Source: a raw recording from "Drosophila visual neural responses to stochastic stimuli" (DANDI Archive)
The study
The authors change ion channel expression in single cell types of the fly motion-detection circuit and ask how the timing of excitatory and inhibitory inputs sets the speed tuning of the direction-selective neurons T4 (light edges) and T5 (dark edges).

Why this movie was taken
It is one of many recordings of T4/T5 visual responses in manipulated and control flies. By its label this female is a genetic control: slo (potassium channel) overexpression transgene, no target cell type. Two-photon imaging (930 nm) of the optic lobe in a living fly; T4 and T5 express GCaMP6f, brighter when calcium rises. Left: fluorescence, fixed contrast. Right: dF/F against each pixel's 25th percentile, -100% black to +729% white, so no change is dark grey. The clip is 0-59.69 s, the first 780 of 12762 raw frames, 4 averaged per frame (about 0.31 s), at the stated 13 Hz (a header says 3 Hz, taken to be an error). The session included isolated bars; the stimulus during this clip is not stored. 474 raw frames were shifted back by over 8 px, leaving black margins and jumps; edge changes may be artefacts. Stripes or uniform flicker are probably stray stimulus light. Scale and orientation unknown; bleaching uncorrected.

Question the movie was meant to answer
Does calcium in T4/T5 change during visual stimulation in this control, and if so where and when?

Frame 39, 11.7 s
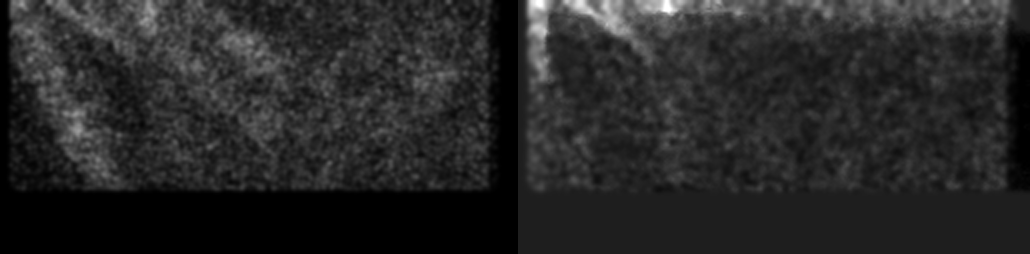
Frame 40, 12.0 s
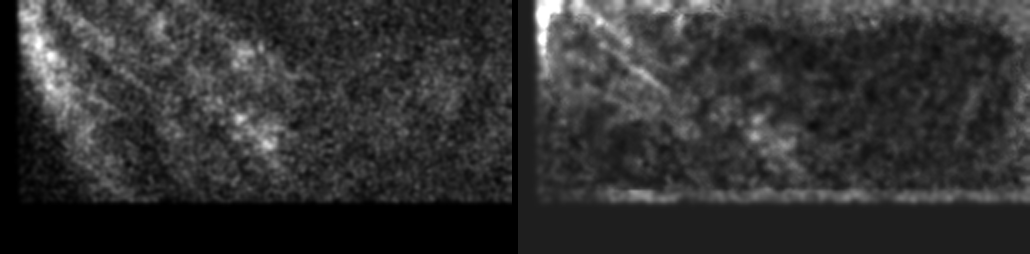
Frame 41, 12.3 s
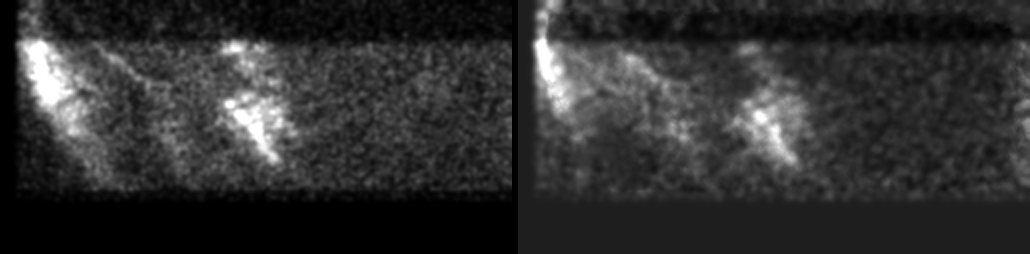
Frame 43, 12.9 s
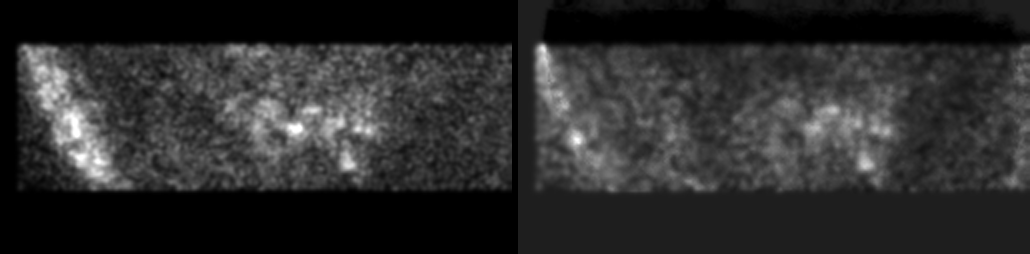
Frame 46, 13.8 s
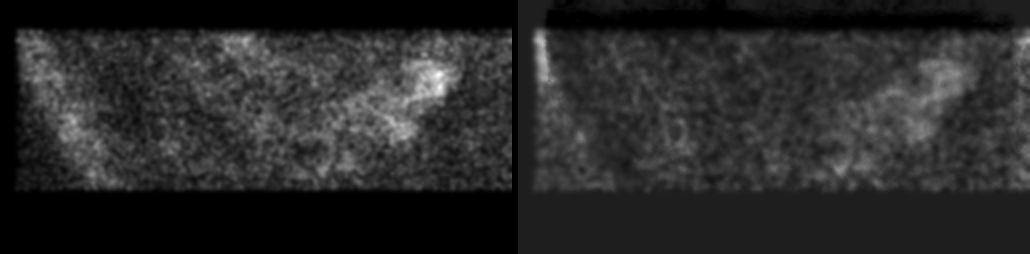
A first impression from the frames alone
The far-end group responds twice within the first trial, and to both sweep directions. A compact far-end patch peaks at 9.8 s (still clear at 10.2 s), falls by 11.7 s, and the same place is active again at 13.8-14.2 s when the outward sweep arrives. It also responds at 33 s and 45.5 s as the inward sweeps begin, and at 57.8-59.1 s. If outward motion comes from the opposite side of the screen, a response 4 s before the sweep arrives there cannot be that edge passing these columns. Possible causes are a response to light onset, another moving border or orthogonal motion in that part of the visual field, or overlap of terminals with different preferred directions where the two strips meet. From established knowledge, T4/T5 are expected to respond only weakly to non-moving light changes, so an onset response would be notable. The repeated activation is seen; its cause is open.

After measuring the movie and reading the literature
Motion-cell patch answers before the sweep arrives
A small patch of motion-detecting nerve endings in one fly's brain brightens about four seconds before the main wave of activity reaches it, and a localised early response in the same two-second window is present in all six flies examined, so it follows the shared stimulus schedule, but what in the stimulus causes it could not be tested.

First, what cannot be run: no stimulus log, later trials, flash control or subtype label were available, so the cause of the early signal is untested. The source paper could not be opened.

What is seen is solid. A patch at the far end of the neuropil in this control fly doubles in brightness at 9.8 s, sinks to +0.17 and reaches +2.97 at 14.2 s as the wave of activity arrives. It is one compact spot, 19.7 null s.d. high against 4.5 for a quiet window. On held-out frames the early rise is +0.84, against at most +0.05 in quiet windows, and it does not follow frame shifts or margins. The same pixels answer at 33.2 and 58.8 s. The claim for 45.5 s is mostly wrong, because that activity lies in another strip; 4 of 5 claimed times hold. A response at 26.2 s was missed.

All five other flies have a localised early rise in the same window, so 6 of 6 have it, with other5 weakest because its whole field rises. It returns at 58 s. A shared stimulus schedule is therefore the simplest account. The second half of the finding is less general: in only 4 of 6 do the early pixels clearly rise again in the outward sweep, and only two have a large second peak.

Background light suggests alternating brightening and darkening epochs, with the outward sweep reaching the imaged columns about 4 s after brightening starts and the inward sweep at once. An edge crossing a wide display would do this; a related study used screens over 270 degrees. This is inference. The reader's logic, that the first signal is not the later edge passing these columns, is sound on that reading.

What drives it is undecided. Motion in another part of the field, or a reflection, has support: inward order in 4 of 6 flies, inward preference in 3 of 6, and a late reverse response in 1 of 6. It also has evidence against it: no such order in 2 of 6, no clear late reverse response in 5 of 6, and in the main fly itself the patch answers both directions. Brightening alone fits the absence of an early darkening response in 5 of 6, but the signal is local and slow, and control T4/T5 hardly answer full-field flashes (PMC13211874), although they do answer local still pulses (PMC5582866). I put these at about 40% and 35%. Overlapping terminals of different subtypes may also make two groups look like one.

The default is ordinary: retinotopic, direction-selective cells answering an unrecorded part of a repeated stimulus. What is left as new is small: the timing of a local early rise in six recordings.

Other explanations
1. Local or overall brightening (light onset) without motion: about 35%. For: starts with the background rise; in 5 of 6 flies it precedes the ON sweep but not the OFF sweep. Against: confined to patches, slow (1-2 s to peak), an early OFF response in 1 of 6 (other3), and T4/T5 hardly respond to full-field flashes in controls (PMC13211874). Local still pulses do drive T4/T5 (PMC5582866), so local brightening stays possible.
2. Up/down border in that part of the field: about 15%, not excluded without the log.
3. Stray light or drift: under 3% for main (rest +0.23, patch +1.04), higher, about 15%, as the sole cause in other5 (rest +0.64).
4. Residual motion, registration or margins: under 3%. In frames 31-35 the shift changes by no more than about 2 px while the patch goes from 250 to 317; in quiet frames the patch correlates weakly with shift (-0.28, -0.21) and margin (-0.23), s.d. 9 on a mean of 154.
5. Spontaneous activity: under 3%, shared time in 6 of 6 flies.
6. Different overlapping terminals (subtypes, T4 with T5) at 9.8 and 14 s: about 50%, compatible with any of 1, 2 or the best explanation; needs subtype-specific imaging.

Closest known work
Nearest: PMC13211874 (passages opened). Same: GCaMP6f in T4/T5 terminals, light onset. There, controls hardly respond to full-field flashes, and T4 responds strongly to onset once C2/C3 are blocked. Different: here the early rise is local, in flies without C2/C3 block, in an unknown stimulus. Left as new: only the timing of a local early rise before the main sweep in six recordings; no new mechanism.
PMC5582866 (passages opened): T5 and T4 respond to 5-degree still pulses, T5 at about 50-100% in the columns around the centre; so the premise that local still light is barely effective is too strong. Different: telescope spots.
PMC10522332 (passages opened): T4/T5 imaging at 930 nm and 6-13 Hz with three screens over 270 degrees and light/dark edges to sort ROIs; does not report this; whether the same rig was used here is inference.
PMC8769539 (passages opened): ON and OFF edges and maps of T4/T5 tuning; no pre-sweep activity in the passages read.
PMC8371135 (passages opened) and PMC5047565 (passages opened): bars and gratings; nothing on this in the passages read.

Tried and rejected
First registration hit its search limit; redone with a wider range. A summary script failed; fixed. Centre-of-mass timing gave strong inward order but could be contaminated by the start of the main sweep; half-rise times with a required dip shrank it to 4 of 6 flies with weaker rho. Earlier 'out' values were relative to a local level that included the early event and so understated the second peak; a check gives them against the quiet baseline. Choosing pixels by their early rise biases that rise upward; a check tests it on held-out frames, though adjacent frames are not fully independent. The dF/F panel was not used, because shifts corrupt its baseline at the edges. Could projection, averaging or excerpting produce it? Averaging 4 raw frames blurs time by 0.31 s and cannot make a 2 s event 4 s before another; 8-bit scaling does not matter at these amplitudes; overlapping terminals in one optical section can make two cell groups look like one; the 60 s excerpt gives at most two early events per fly, so trial averages are missing.
Tests the claim needs and I could not run: stimulus log against trials, averages over the full recording, flash control, subtype-specific imaging.

